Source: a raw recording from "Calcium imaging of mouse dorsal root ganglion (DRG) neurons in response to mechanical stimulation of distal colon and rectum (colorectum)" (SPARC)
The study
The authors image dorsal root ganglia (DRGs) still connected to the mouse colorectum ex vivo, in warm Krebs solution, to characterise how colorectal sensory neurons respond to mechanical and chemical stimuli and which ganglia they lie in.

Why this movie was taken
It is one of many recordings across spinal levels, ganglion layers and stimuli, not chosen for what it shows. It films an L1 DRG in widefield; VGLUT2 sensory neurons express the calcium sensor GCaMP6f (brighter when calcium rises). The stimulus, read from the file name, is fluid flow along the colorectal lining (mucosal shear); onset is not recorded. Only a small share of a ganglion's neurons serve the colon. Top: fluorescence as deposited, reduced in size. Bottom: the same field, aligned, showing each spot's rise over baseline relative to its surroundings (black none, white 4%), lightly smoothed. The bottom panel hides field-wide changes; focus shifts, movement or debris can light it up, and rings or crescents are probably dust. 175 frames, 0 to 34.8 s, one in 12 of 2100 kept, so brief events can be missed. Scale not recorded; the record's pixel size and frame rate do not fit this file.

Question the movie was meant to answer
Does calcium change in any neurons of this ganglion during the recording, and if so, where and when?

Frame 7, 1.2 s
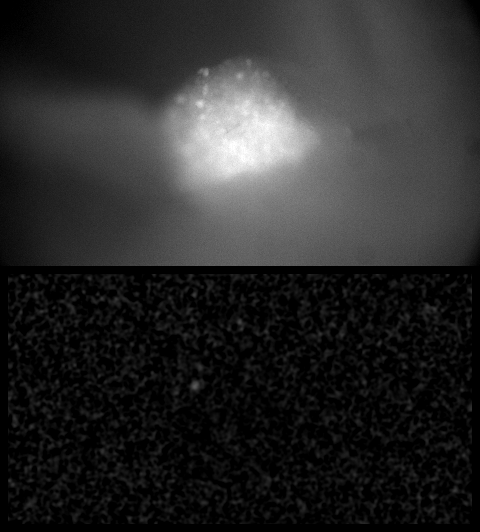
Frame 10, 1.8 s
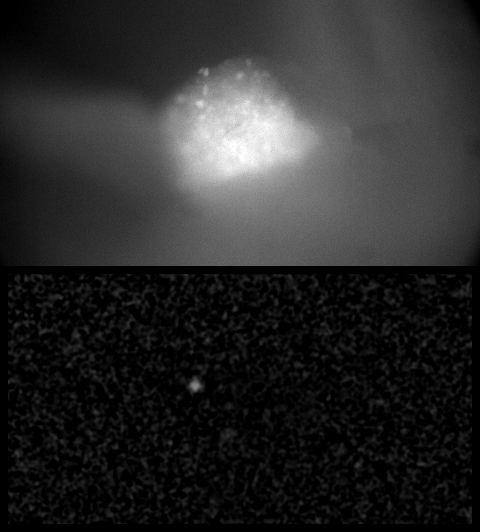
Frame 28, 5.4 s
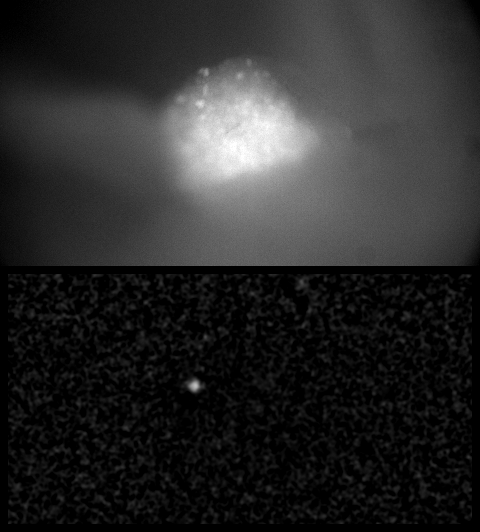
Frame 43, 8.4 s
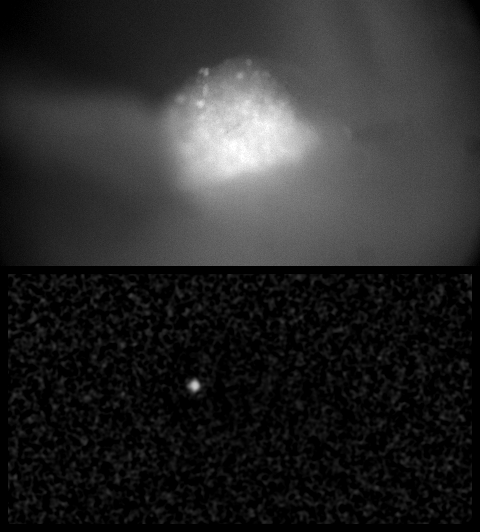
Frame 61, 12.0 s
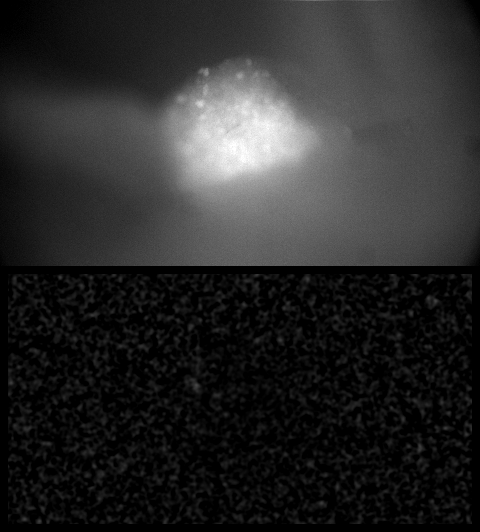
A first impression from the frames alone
One neuron ramps to a calcium plateau lasting several seconds while most of the ganglion stays silent. Seen: a soma-sized, stationary patch appears near 1.0 s, reaches about 2% by 1.8 s, creeps to about 3% near 8-9 s, then takes about 3-4 s to fade. Established: GCaMP6f normally fades within about a second after a brief volley. Inference: firing was sustained and did not adapt quickly, or store release or mitochondrial buffering prolonged the signal. The plateau creeps upward rather than sagging, which is not typical of an adapting mechanoreceptor. A slowly adapting shear afferent, a sensitised ending and an ongoing spontaneous bout all remain possible.

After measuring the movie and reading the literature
One sensory neuron stays active for ten seconds
One nerve cell in a mouse sensory ganglion held raised calcium for about ten seconds, most simply because it kept firing; the rise began before any visible tissue movement, but what set it off could not be tested.

What could not be tested comes first: there is no flow log, no spike recording, no drug, no no-flow movie, and this soma could not be found in the other L1 movies. The event is therefore seen; its cause is inferred.

One soma of this L1 ganglion held raised calcium for about ten seconds. In the upper, unprocessed panel it climbs from about 1 s, is steadily above 3 sd from 1.4 s, reaches about 4% by 2.4-4 s and 5% at 8 s, and is back by 12-13 s. None of 200 other positions exceeded 0.3%, and none of 100 met the bout criterion. Movement was at most about 0.2 px with flat focus. The upper panel shows no sign of temporal averaging, so the display processing did not make it. The upward creep is real but modest.

Sustained firing is the simplest cause. GCaMP6f signals in this preparation summate above 0.5 Hz and return in 1-2 s. The same cell has a brief event at 26.2 s with a decay constant of 0.96 s; the plateau's final fall has 1.2 s. Measured from 8.2 s, however, it is 2.1 s, so firing tapered or clearance was slower; buffering may contribute. No spikes are resolved.

Whether shear drove it is open. The rise precedes clear motion, at 3.2-5.2 s. Strong long bouts also occur in 4 cells of 3 of 5 other movies, all distension, and 3 of these 4 are up by 3.2 s, before motion steps start in the two L1 distension movies. That favours activity not evoked by the stimulus. Two measurements go against it. Counting the main cell, 4 of 5 bouts are up in the first tenth of a recording, which suggests something tied to its start. And in the only other shear movie, both clear cells burst together at 2.4-4.6 s, before obvious motion, and no strong long bout occurs. Only 2 of the 4 sibling bouts resemble a plateau. I give a spontaneous bout about 45%, shear 25%, a recording-start effect 18%.

The record and the parts of the paper I read mention no such bouts, and its 0.3-5 Hz filter for shear would suppress them. The nearest paper, PMC6513768, already shows sustained elevation during repetitive firing, and spontaneous DRG activity is known from PMC11017743. What is left as new is one cell in one movie. All movies are filed under one zymosan mouse, and the main file's animal is uncertain, so nothing can be said about inflammation. Full-rate data with the valve log and a no-flow recording would decide.

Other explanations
1. Shear-evoked sustained firing (slowly adapting or sensitised afferent), about 25%. For: file name; 2 L5 shear cells burst together before visible motion. Against: rise precedes measured motion by about 2 s; the other shear movie has no strong long bout. Deciding test: valve log. Not available.
2. Firing triggered by the start of recording (light or other), about 18%. For: 4 of 5 strong bouts are up by 3.2 s. Against: one starts at 17.8 s; the main cell's second event is at 26 s. Test: recording with delayed illumination. Not available.
3. Store release or mitochondrial buffering as the main cause, about 10%. For: smooth plateau, no resolved spikes. Against: final decay near the brief event's; but from 8.2 s tau is 2.1 s, twice the brief event's, which goes against a pure read-out of abruptly ending firing. Test: drugs, spikes. Not available.
4. Movement, focus, dust, display: under 2%.

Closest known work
Nearest: PMC6513768 (opened). Same group, preparation and sensor. Same: signal summates above 0.5 Hz, stays raised at 8 Hz without resolved spikes, returns in 1-2 s. Differs: root stimulation; colon responses described as a few spikes. Left as new: only that one L1 cell did this for about 9 s in a shear recording.
PMC7991386 (opened): same rig; 0.5 Hz transients last 1.31 s, baseline climbs above 0.5 Hz; no unstimulated bouts in what I read.
PMC11017743 (opened): spontaneous GCaMP6s activity in L4 DRG in vivo, 31.5% of cells after CFA against 10.2% in controls, mostly blocked by lidocaine on the nerve. Differs: hind paw, in vivo; no ten-second bout in the passages read.
PMC6709205 (opened): GCaMP6s in PV DRG neurons; over 50 spikes can give a plateau in the decay. Differs: slower sensor, electrical stimulation.
PMC3791392 (opened): maintained colon stretch gives maintained calcium discharge in endings, none when slack. Differs: endings, stretch.
PMC5106201 (opened by keyword): little of use.

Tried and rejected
Spike-locked steps: fluctuations equal noise at 5 frames/s. Motion as cause: controls flat, motion too small, though R2 is 0.19. Bleaching: field-wide gain falls about 1.7%, monotonic, too small. Same soma in other L1 movies: field does not match. The L5 bout cell (239, 89) in the L5 shear movie of the same field: only events of about 3% at about 20 and 33.6 s, no long bout.
Withdrawn after rechecking: the L1 Lyr1 cell at (218, 106), counted in my first draft as a 12.6 s bout, since in the raw ratio its longest run is 3.6 s and motion explains 45%; the weaker T12 signals (2-3%); and the statement that such bouts are common in the dataset. L1 Lyr2 gave 1 of 100 random positions passing the strong criterion, so false positives occur where tissue moves most.

